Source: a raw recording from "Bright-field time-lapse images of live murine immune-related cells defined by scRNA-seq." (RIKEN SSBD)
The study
The depositors filmed single live mouse cells, then isolated each with an automated cell picker and profiled it by single-cell RNA sequencing, which gave its type. One set covers three cell lines (T cell, leukemia, hematopoietic progenitor), apparently imaged as a mixture (inferred from the file name); another covers primary blood CD4+ T, CD8+ T and B cells.

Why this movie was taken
It is one of many recordings pairing a cell's bright-field images with its sequencing-defined type; it was not chosen for a particular event. This cell was assigned to the leukemia line. No treatment, stimulus or control is recorded; medium, temperature and substrate are unknown. Transmitted light, Nikon Ti2-E, 20x objective, one focal plane. Grey levels are optical contrast and depend on focus; there is no fluorescent marker. 30 frames, 1 min apart, 0 to 29 min. The field is 32 x 32 µm, enlarged 4x from 100 x 100 px (0.08 µm per pixel as shown), with fixed contrast. The crop appears re-centred on the cell in each frame (inferred), so travel across the dish cannot be measured. Any other cell in view is of unknown type.

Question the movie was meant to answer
What do the shape, outline and internal texture of this cell look like over 29 min, and do they change?

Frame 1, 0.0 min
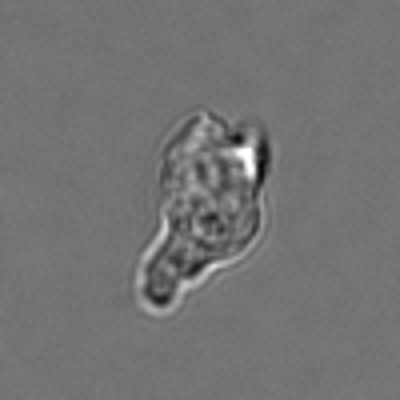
This is a single living mouse cell, later assigned by its RNA to a leukemia line. Blood-lineage cells like this have a soft cortex of actin and myosin II beneath the plasma membrane. In related leukocytes, actin assembly pushes out a broad front, while myosin contraction squeezes the rear into a narrow tail, the uropod; with weak adhesion or high cortical tension, such cells round up or bleb instead. The recording follows undisturbed shape and texture for 29 min, asking whether this cell holds one form or keeps remodelling it.

At the start the cell is elongated and asymmetric, so its cortex is not under uniform tension. It is roughly 16 µm long, with a body about 8 µm wide that narrows to a blunt, knob-ended projection about 3 µm across. The wide end has an angular, pleated margin, which suggests a thin, spread lamella. That layout fits a polarised cell with a front and a uropod, but one frame cannot show which end leads. Next to the wide end sits a strongly refractile structure, perhaps a raised membrane fold or bleb, or an attached particle. The interior is granular, probably organelles and vesicles, with no clear nuclear outline. The continuous outline and textured cytoplasm give no sign of lysis.

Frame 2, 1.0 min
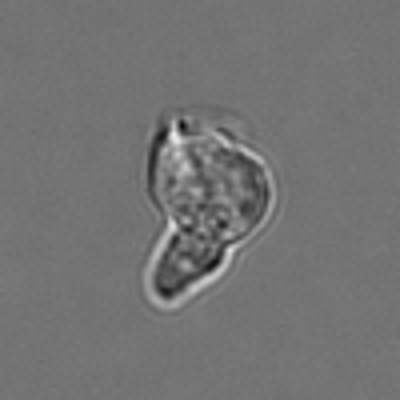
The cell is moving toward its wide end, probably by crawling, while actively remodelling. Against the faint fixed texture of the background it has shifted about 3 µm along its own long axis, with the knob-ended projection behind, so in this interval the wide end leads. The body has widened to nearly 10 µm and bulges smoothly on the flank that carried the refractile structure. The projection has become a wedge, with a clear notch on both sides where it meets the body. Myosin-driven contraction at this neck and in the tail could push cytoplasm into the body, although the tail's broader base shows that it was not simply squeezed thin.

The strongly refractile structure has gone from its flank, and a smaller bright peak now stands on the opposite side of the wide end. This favours short-lived membrane folds or ruffles over an attached particle, though rolling of the cell could contribute. A faint arc extends beyond the wide end, probably a thin actin-rich veil or a shallow bleb at the leading edge. Small granules, probably vesicles, are now clearer near the neck.

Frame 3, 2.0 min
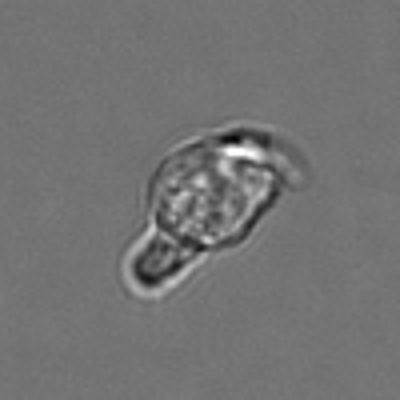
The cell is advancing fast behind a reorganised front, keeping the same body-and-tail polarity. It has covered about 7 µm in one minute toward its wide end, measured against the fixed background texture, and the tail tip has come forward almost as far. At the leading end the small peak and faint arc have given way to a broad, strongly refractile ridge with a thin veil curving around the margin. That crescent fits an actin-driven ruffle folding upward from a lamella, although a shallow bleb would look similar.

The long axis has swung by about 30 degrees toward the direction of travel. Because both ends moved forward and the body went furthest, steering by off-centre protrusion explains this better than the cell spinning on one fixed contact.

The tail has shortened from about 6 to 5 µm and become more parallel-sided, with a sharper boundary across the neck. Cytoplasm has probably passed forward under myosin contraction, but tilt could also shorten it. The neck boundary may be a cortical constriction or the body overlapping the tail. The interior granules have rearranged, without a recognisable nucleus.

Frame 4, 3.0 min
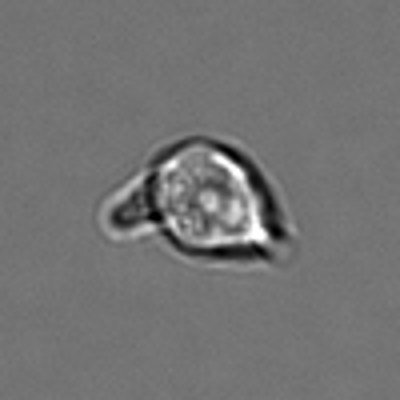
The cell keeps its body-and-tail polarity but is turning: its body has swung around the tail, whose tip has hardly moved. The tip has stayed within about 2 µm of its place on the background while the cell as a whole has shifted nearly 5 µm sideways, and the long axis has rotated by about 40 degrees. This fits a tail still held by a contact while the body pivots about it, with off-centre protrusion or cortical tension supplying the swing.

The broad front has been drawn into a point. The crescent ridge and veil have collapsed into a tapered corner opposite the tail, with a faint extension beyond it. Local actin assembly could narrow the leading edge this way, though a folding lamella or a retraction fibre stretched from a lingering contact would look similar. The tail has shortened again, from about 5 to 4 µm, and now tapers to its tip, consistent with continued myosin-driven emptying into the body.

A thicker refractile rim around most of the body suggests steeper sides, perhaps from partial rounding, although a focus change could contribute. Round inclusions about 2 µm across stand out inside, possibly vacuoles or nuclear structure.

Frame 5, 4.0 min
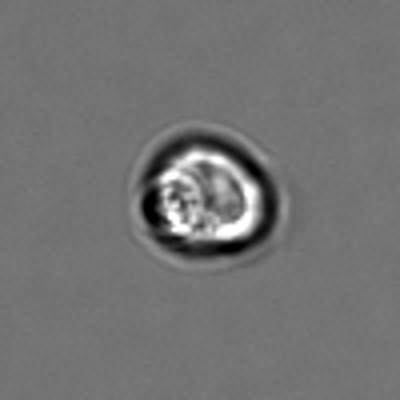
The cell has rounded up within one minute by drawing its pointed front back onto its tail. It has shortened from about 15 µm to a compact form of roughly 11 by 10 µm. The edge on the tail side stays where the tail tip was, while the pointed corner has come back by about 3 µm, so the whole cell has shifted toward its tail. The corner's contact probably released and tension across the actin-myosin cortex pulled the membrane and contents toward the end that still held. The pointed corner at 3 min was therefore an edge about to retract. The tail may have filled, or the body may have settled over it, since a dark cap remains where it joined. The thicker refractile rim fits a taller, steeper-sided cell, although focus contributes.

The contents remain polarised: coarse granules crowd the former tail side, while a smoother oval, about 4 by 5 µm, lies opposite behind a curved boundary. This could be the nucleus, with organelles behind it as in other polarised leukocytes, but a large vacuole is possible. The intact outline gives no sign of lysis.

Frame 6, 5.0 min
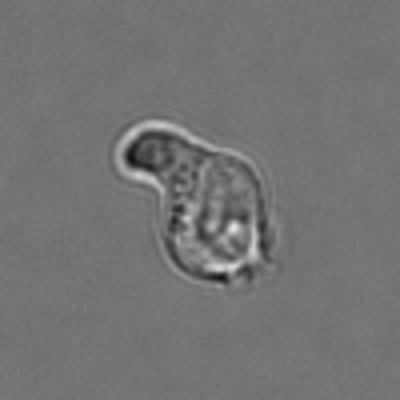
The cell has ended its rounding and moved off again, leaving a projection behind it. Its body has shifted about 4 µm against the fixed background, and the cell has stretched from about 11 to 15 µm. The blunt, bent projection, about 4 µm long, lies within the area the rounded cell occupied a minute ago, so it is better read as a tail left behind by a departing body than as a lobe pushed outward. It sits near the granule-rich side where the earlier tail disappeared. The rounding therefore erased the outline but probably not the internal axis, and the tail may simply have stayed attached beneath the body.

The thick refractile rim has faded over the body, consistent with flattening, though focus may contribute. At the end opposite the projection, now the leading side, the margin is pleated with small points, probably ruffles at a new front.

Granules still lie between the projection and the smoother compartment, which has lengthened to roughly 8 µm with the body. Its persistence favours a deformable nucleus over a vacuole, and with the body moving away from it the projection resembles a uropod.

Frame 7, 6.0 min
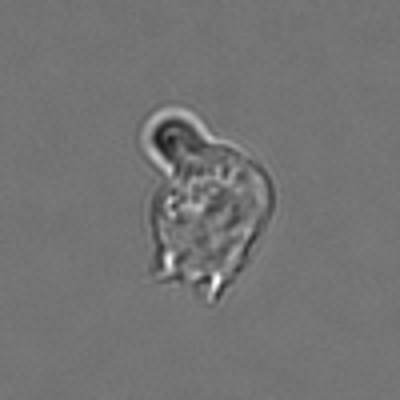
The cell has spread its body and rebuilt the body-and-tail layout it had at the start, so the rounding at 4 min was a brief interruption. It has moved about 2.4 µm further toward its pleated end, and the projection tip follows. The body has widened from about 8 to nearly 10 µm and its rim and interior have lost contrast, consistent with flattening, although focus may contribute. The projection remains about 4 µm long and strongly refractile, so it is probably a thick knob. It has straightened toward the long axis and gained a sharper neck, fitting a contractile uropod at the trailing end.

The leading margin now has two refractile points about 4 µm apart with a scalloped edge between them. These could be actin-rich folds on a broad lamella; the fairly straight flanks leading to them would also fit membrane held taut by contacts. Since 2 min the cell's axis has turned by more than 90 degrees, so the present course is nearly perpendicular to its first one or beyond.

Granules have spread into an irregular band across the body near the neck. The smoother compartment can no longer be traced, weakening its identification as the nucleus, though flattening could hide a nuclear outline.

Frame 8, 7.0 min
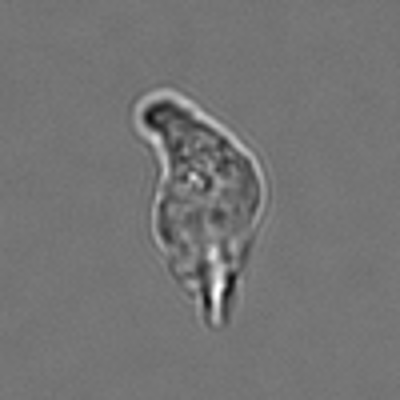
The cell is advancing and stretching along its axis while gathering its leading, pleated end into a single spike. It has moved about 4.5 µm, its front edge by more than 5 µm and its tail tip by about 3 µm, so it has lengthened from about 16 to 19 µm. The body has narrowed from nearly 10 to about 8.5 µm, as expected if roughly constant contents are drawn lengthwise. The two refractile points have been replaced by one strongly refractile process about 2 µm wide, projecting roughly 3 µm beyond the body. The margin between them has probably gathered into a thick fold. Because the process reaches onto new ground, a raised, actin-rich ruffle or narrow protrusion is more likely than membrane stretched behind a retreating edge.

At the trailing end, the sharp neck has opened into a smooth taper and granules now lie closer to the knob. Relaxation of a contractile neck, with cytoplasm flowing in, would explain this, as would tension along the cell while the front outpaces the rear. Granules still favour that half, but no nuclear boundary has reappeared.

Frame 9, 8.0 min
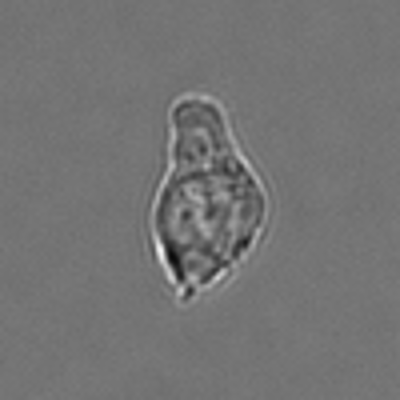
The cell is carrying on toward its spiked end and drawing its rear up behind it. It has moved nearly 6 µm in the minute; the tail tip has come forward by about 6 µm and the front edge by about 4 µm, so overall length has fallen from about 19 to 16.5 µm. The front edge now lies beyond the place the 3 µm spike had reached, so the spike has been overtaken by the advancing margin, leaving a nub of roughly 1 µm. Thick refractile margins converge on it, probably steep folds where the front has narrowed.

At the trailing end, the dense knob has become a smooth, low-contrast lobe about 4 µm wide and 6 µm long, with a few granules inside. A relaxing, flattening uropod refilled by cytoplasm would look like this. Its filling while it is pulled forward shows that a trailing projection need not be a shrinking one.

A dark arc now crosses the body at the base of the lobe, bounding a rounded region of roughly 8 by 6 µm with dark spots. This is probably the nucleus, with its chromatin or nucleoli, too large to enter the lobe easily, though a cortical fold could also draw the arc.

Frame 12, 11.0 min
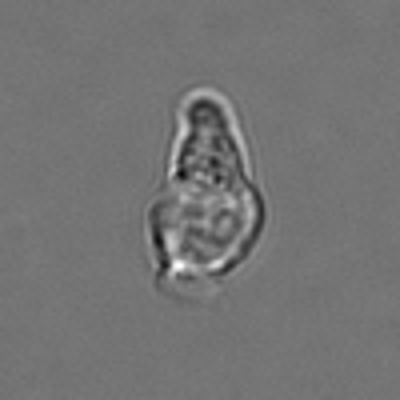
The cell is travelling in bursts toward its wide end, cycling that end through spike, loss and re-spreading. It jumped about 9 µm by 9 min, front and tail together, slowed to under 2 µm in the next minute, then moved about 4 µm by 11 min. A refractile spike about 3.5 µm long stood at the front at 9 min. At 10 min the rounded body, with a ragged, pleated margin, reached the place the spike tip had been, so the margin had filled in up to it. By 11 min a thin, granule-free veil extends about 2 µm there. This fits an actin-rich lamella that repeatedly folds up and spreads again, although a shallow bleb is possible.

Meanwhile the trailing lobe condensed into a dense knob behind a sharp neck at 10 min, during the slow minute. It then lengthened from about 5 to 7.5 µm as a cone packed with granules while the body moved ahead. Cytoplasm and organelles may have been squeezed into it, or it may have been drawn out. The order of veil, mottled rounded region (probably nucleus), then granules and tail matches migrating T cells, in which the microtubule-organising centre lies behind the nucleus in the uropod (PMC2808253).

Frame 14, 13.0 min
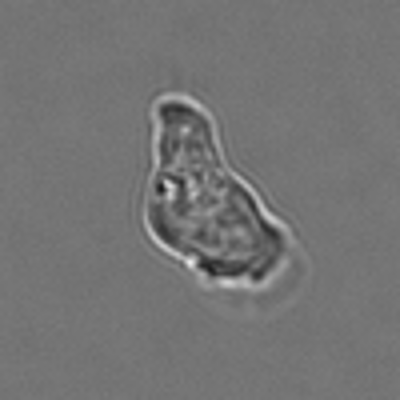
The cell is making its largest advance so far behind its largest veil, and is bending toward it. After about 2 µm of progress to 12 min, when the 11 min veil had given way to a ragged, refractile block about 5 µm wide and 4 µm long, it moved about 10 µm in the next minute. By 13 min a granule-free fan about 9 µm across reaches 2.5 to 3 µm beyond the dense, pleated margin. Its low contrast and its place at the fast-moving edge fit a thin, actin-rich lamella better than a thick bleb.

The fan is skewed to one flank. The body has swung about 30 degrees that way while the trailing projection has turned less, and the path itself has veered about 20 degrees to the same side. This favours steering by the front over whole-cell pivoting, at least here.

The projection tapered to a knob at 12 min, then refilled to about 5 µm wide with a few granules, so cytoplasm probably still moves into it even as it is carried forward. A refractile inclusion now sits at its base, perhaps a vacuole or membrane fold. The mottled region, the possible nucleus, has lost its clear boundary.

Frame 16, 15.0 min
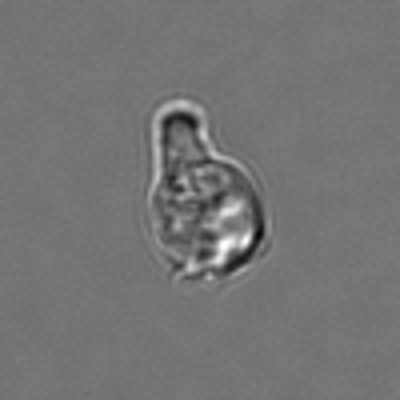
The cell has moved on over the ground its fan had covered and then slowed, gathering its front into a thick, rounded body. It advanced about 9 µm by 14 min, still on the course it took when the fan skewed, so the steering at 13 min did alter its path. The fan had thinned to a faint arc at the front by then. By 15 min progress had dropped to about 4 µm, the body lay more nearly in line with the projection, and only a few ragged points remained at the wide end. Weaker actin assembly or adhesion there, with cortical tension unopposed, would explain the slowing and rounding.

Strongly refractile patches now sit inside a dark crescent along the flank toward which the fan had skewed. They are probably lamella folded back over the body, like the earlier ruffles, though a bulging flank acting as a lens or new vacuoles could look similar.

The trailing projection has narrowed from about 5 to 4 µm and largely cleared of granules behind a sharper neck. Cytoplasm has probably moved back into the body under contraction, as expected of a uropod.

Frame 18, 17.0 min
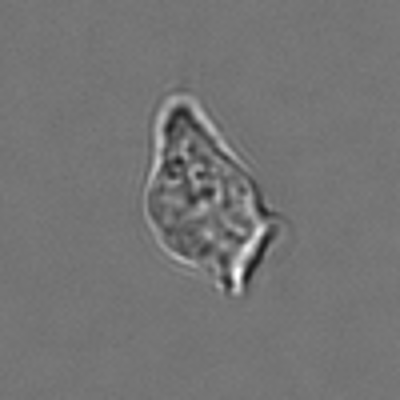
The cell has slowed while rebuilding its protrusion on the flank where the fan formed at 13 min, and has changed from a necked form into a taut cone. It moved less than 2 µm to 16 min and about 3.5 µm to 17 min, veering toward that flank. By 16 min the refractile patches had largely faded and a thin outer veil about 1 to 1.5 µm deep bordered it. Their rapid loss argues against the vacuoles I allowed at 15 min. By 17 min a strongly refractile ridge about 6 µm long stands there, probably lamella raised into an actin-rich ruffle. Repeated use of one flank suggests a locally persistent protrusive site.

At 16 min the projection was still a knob, with granules banded at the neck behind a rounded, mottled region that may again be the nucleus. Within the next minute the neck opened and granules spread into the cone's base. The cell has lengthened from about 14.5 to 16.5 µm as the ridge end moved slightly further than the tail tip. The straight flank between tip and ridge suggests tension along the cortex, as when a pulling front draws out an attached rear.

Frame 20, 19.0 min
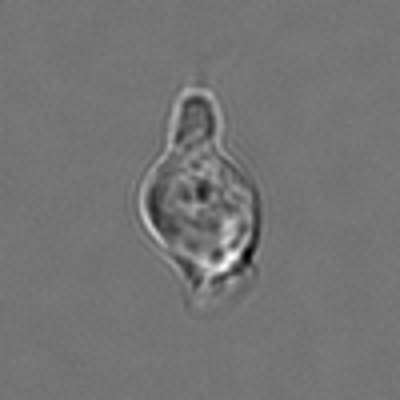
The cell keeps moving at about 3 µm per minute as it loses its taut cone, spreads sideways, then pinches off its neck again and pushes a new veil from its leading end. By 18 min the ridge had shortened to about 3 µm and the body had widened to roughly 10 µm, bulging on the opposite flank, with ragged points and a small spike along the margin. The straight flank was gone; the tail tip had come forward more than the front, so the tension was probably relieved by the rear letting go.

By 19 min the broad cone has become a projection about 4 µm wide, its granules largely cleared toward the body, probably by contraction at the neck, as in a uropod. A low-contrast fan, probably lamella, reaches 2 to 3 µm beyond a refractile fold at the wide end, and the front edge has advanced about 4 µm. The veils at 11 and 13 min appeared while the projection was filling, so emptying of the rear cannot be the sole driver of veil extension. The fold still favours the flank used at 13 and 17 min. A very faint trace behind the projection tip may be membrane left on the path.

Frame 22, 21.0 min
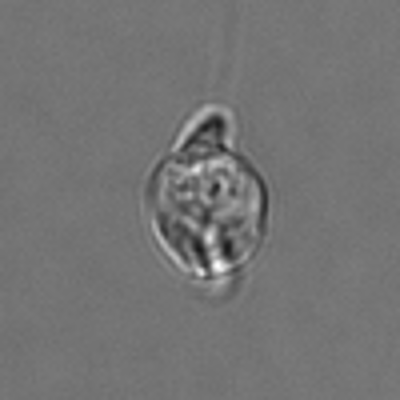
The cell has paused, then lurched forward by pulling in its rear, leaving a faint strand behind. To 20 min it barely moved; the fan shrank to a ragged margin while the projection stayed nearly 6 µm long with a sharp neck. By 21 min the cell had advanced about 7 µm. The tail tip came forward by a similar distance while the projection shortened to a bent wedge of about 4 µm, its contents probably pulled into the rounder body. This is the behaviour of a uropod detaching and retracting under myosin contraction.

A pair of faint lines already ran back from the tip at 20 min. At 21 min it still reaches the edge of view, at least 8 µm, along ground the tail has just crossed. In neutrophils, uropods stretched by adhesion can detach and be left as trails (PMC7806483); a membrane tether of this kind is the likeliest reading, though a thin filopodium or stray fibre remains possible.

Dark and refractile streaks now converge on the wide end, probably folded or puckered lamella. The small blurred bulge beyond them could be a raised ruffle or bleb. The cell is rounder, but unlike at 4 min its front has moved forward.

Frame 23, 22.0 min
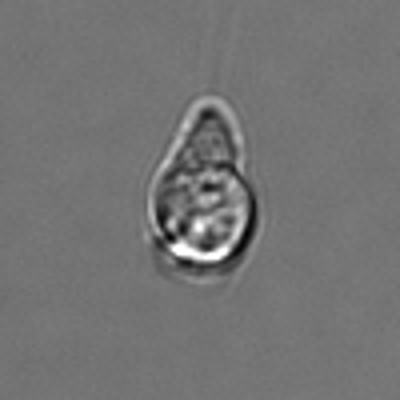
The cell has stopped short of full rounding and, while moving another 3 µm forward, has let part of its contents enter the trailing projection. The rounded body has shrunk from about 9.5 to 8.5 µm across while the projection has lengthened from about 4 to 5.5 µm and straightened, with overall length nearly unchanged. Its tip also came forward, by nearly 3 µm, so it lengthened because the body moved ahead faster and probably because cytoplasm passed through the opened neck. The new cone holds only a few granules, so fluid cytoplasm has probably moved more readily than organelles. A dark curved boundary separates it from the coarsely mottled body, which may hold the nucleus.

At the leading end, the puckered streaks have given way to a smooth, strongly refractile crescent with a faint veil about 1 µm deep beyond it. This fits a steep, tense body edge with a thin lamella restarting beneath it, although a shallow bleb or focus could contribute.

The paired strand persists and still lines up with the tip as the cell moves on, so it lengthens behind the tail. That supports a tether over a stray fibre. A tethered, trailing projection can therefore refill as well as empty.

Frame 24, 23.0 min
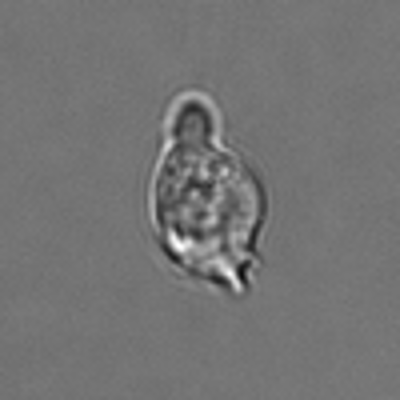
The cell has re-spread its body and pinched the projection back into a knob, reversing the partial rounding of the last two minutes, while its forward movement slows to under 2 µm. The cone has become a knob about 4 µm long behind a sharp neck, nearly free of granules, and its tip has stayed almost in place, so cortical contraction there has probably returned cytoplasm to the body. The body has widened only slightly, to about 9 µm, but its thick refractile crescent has shrunk to a patch and finer granules are visible, consistent with flattening, although focus may contribute.

The veil at the wide end did not grow into a fan. That margin now tapers to a forked, refractile corner toward one flank, probably lamella gathered into a ruffle, though membrane held by a contact could look similar. A smoother strip along that flank may be newly spread, organelle-poor cytoplasm.

The paired strand has become much fainter but can still be traced behind the tip. It may be lifting out of focus, thinning or beginning to detach; it remains aligned with the rear of the cell, as a trailing tether would.

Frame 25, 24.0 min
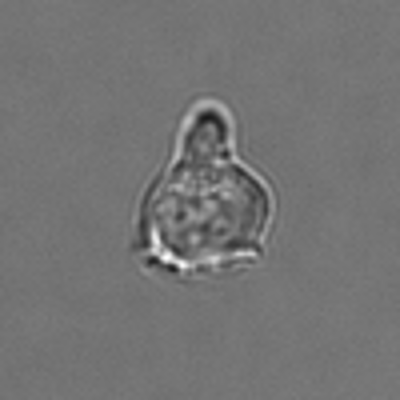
The cell has almost stopped travelling and is spreading its wide end sideways, replacing the forked corner with a broad, pleated margin. It has shifted by less than 1 µm on the background, with the projection tip in place and the front edge drawn back by about 2 µm. The body has widened from about 9 to nearly 11 µm, while overall length has fallen from about 16 to 14 µm. The margin is now a nearly straight refractile fold about 9 to 10 µm across, with a pointed corner at each end and a faint fringe beyond. Actin assembly along the whole edge could spread a lamella and ruffle it this way; membrane held between two contacts would look similar. The brightest part of the fold now lies toward the flank opposite the earlier fork, so protrusion is not confined to one persistent site.

The projection keeps its length but has broadened at its base on one side, and a little granular material now enters it, probably as the neck relaxes. Fine granules band the neck, behind a rounded, mottled region with dark spots. This again resembles a nucleus with chromatin or nucleoli, perhaps clearer because the body has flattened, although focus may contribute.

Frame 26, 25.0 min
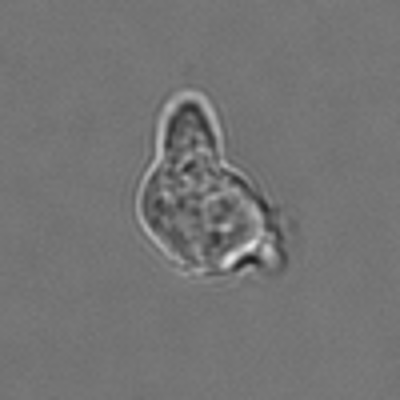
The cell remains parked but has shifted its body about 2 µm sideways, gathering its broad front back into one corner and bending toward it while the projection refills. The projection tip and the leading edge keep their places on the background, so the rear probably still holds. The pleated margin, about 9 to 10 µm across at 24 min, has cleared from one flank, which is now smooth and rounded. A refractile ridge about 3 to 4 µm long remains at the other corner, with a blurred lobe about 2 µm beyond it. This is probably lamella lifted into an actin-rich ruffle, though membrane held by a lingering contact or a small bleb would look similar. The corner lies on the side of the 23 min fork, so protrusion can shift across the margin but seems to return here.

The projection has lengthened by roughly 1 µm and broadened at its base, with granules now reaching about halfway along it. A relaxing neck and contraction of the cleared flank could drive that flow. A rounded, spotted compartment about 4 to 5 µm across has appeared behind the ridge, possibly part of the nucleus, although a vacuole is possible.

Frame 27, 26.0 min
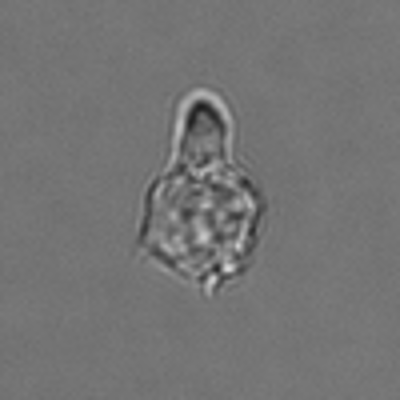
The cell has withdrawn its one-sided ruffle, straightened, and spread its body into an angular, many-cornered shape while clearing granules from the projection. The ridge and blurred lobe at the 25 min corner are gone, leaving a refractile spike about 1.5 to 2 µm long nearer the midline. As at 15 min, the turn was not sustained.

The smooth, bright-rimmed flank has become straight, dark-edged segments meeting at a pointed corner. The projection keeps its bright rim, so a whole-field focus shift is unlikely; the body edge has probably thinned or lowered, with membrane taut between small contacts or protrusions. A cortex puckering as it contracts could also look faceted.

The projection has narrowed from about 5 to 4 µm without shortening, and its granules now stop near its base. Contraction there probably returned organelles to the body, as in earlier emptying phases. Coarse mottling fills the body, and the rounded compartment seen at 25 min cannot be traced, so its nuclear identity remains unsupported.

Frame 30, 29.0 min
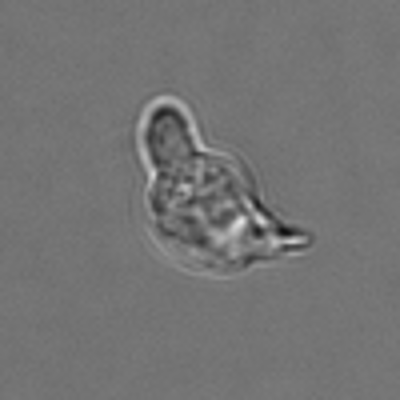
The cell has resumed fast travel, swinging its front spike around the body and starting a thin veil as the movie ends. By 27 min the spike had grown from about 2 to 5 µm, while the neck opened into a cone and overall length reached about 19 µm, though the cell advanced only about 2 µm. It then moved 6 to 7 µm in each of the last two minutes, and its tail tip came forward with it. Stretching of the front thus preceded release of the rear.

The spike shortened and swung roughly 80 degrees in two minutes, while the projection tilted only about 20, so the cell bent rather than simply pivoting, and its path turned toward the spike's side. The spike tip itself shifted about 6 to 7 µm each minute, so it was not held at one fixed contact; off-centre actin assembly is likelier.

By 29 min a granule-poor rim, probably lamella or a shallow bleb, borders the outer curve of the bend, away from the spike. This weakens the idea of one persistent protrusive site. Neck contraction has probably re-formed the nearly granule-free, 5 µm projection.

Over 29 min the cell travelled about 90 µm net, wide end leading for nearly all of it, while repeatedly rebuilding its body-and-projection layout without visible lysis.

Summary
The cell travels with its wide end leading and its projection trailing, probably crawling by actin-driven protrusion in front and actin-myosin contraction behind; the molecules are inferred from shape, as nothing was labelled. Although the view follows the cell, the faint fixed background texture slides past it, and shows about 90 µm of net travel along a path of about 118 µm, from under 1 to about 10 µm per minute. It set off toward its first wide end (0 to 2 min), pivoted about its tail (3 min), rounded up onto the tail's position (4 min), and left on a course more than 90 degrees from the first (5 min), broadly kept to the end. Travel came in bursts (8 to 9, 12 to 14, 20 to 21, 27 to 29 min) separated by slow spells, the longest at 23 to 26 min. The leading end alternated between thin veils, probably lamella (11, 13, 19 min), and refractile folds or spikes (7, 9, 17, 27 to 29 min). The projection switched between a necked knob and a broader cone. A faint strand trailed from it, clear at 20 to 22 min and fading by 23 min, so it behaves as a uropod.

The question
The movie answers the question clearly for shape and outline, and partly for texture. The outline changes from minute to minute: elongated (0 min), rounded (4 min), bent with a blunt projection (5 min), fan-bearing (13 min), teardrop-shaped (22 min) and spiked (29 min). The body-and-projection layout nevertheless keeps returning, aligned with travel. The interior stays granular but rearranges. Granules often gather near the neck, behind the probable nuclear region, while the projection is sometimes nearly clear (23, 29 min). The nucleus cannot be identified reliably, and focus and cell height affect the contrast. Three other cells of this line, from other plates, moved only 5 to 16 µm net, so such travel is not shared by all. A rounded progenitor cell on the same plate moved steadily in a broadly similar direction, so drift in the medium may contribute; this cell's different first course, turns and pauses argue that it is not simply carried.

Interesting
First, after rounding, the body moved away and the projection was left inside the rounded cell's former outline, near the granules (4 to 5 min). The tail contact, and with it the polarity axis, may have survived while the cell turned. Confidence is moderate for the position, low for the cause. Filming many rounding events with labelled centrosome and membrane in three dimensions would test this.

Second, the trailing projection refills with few granules at 22 min and is nearly clear at 29 min, although granules packed it at 11 min. The neck may sometimes hold organelles back while fluid passes. The pattern is fairly clear, the mechanism uncertain. In motile leukocytes lysosomes move to the uropod and raise myosin II activity there (PMC8184920), so tracking labelled lysosomes and myosin, with and without myosin inhibition, would test it.

Third, protrusion and travel are only loosely coupled. The largest fan (13 min) falls within the fastest two minutes, but the fan at 19 min preceded a pause, and the front ruffled at 24 to 26 min with almost no progress. Adhesion of the front, or release of the rear, may decide whether protrusion becomes travel; the 20 to 21 min advance came as the tail tip was pulled in. Confidence is moderate for the pattern, low for the cause. Faster imaging of labelled actin and contacts on surfaces of differing adhesiveness, in a fixed field, would test it.

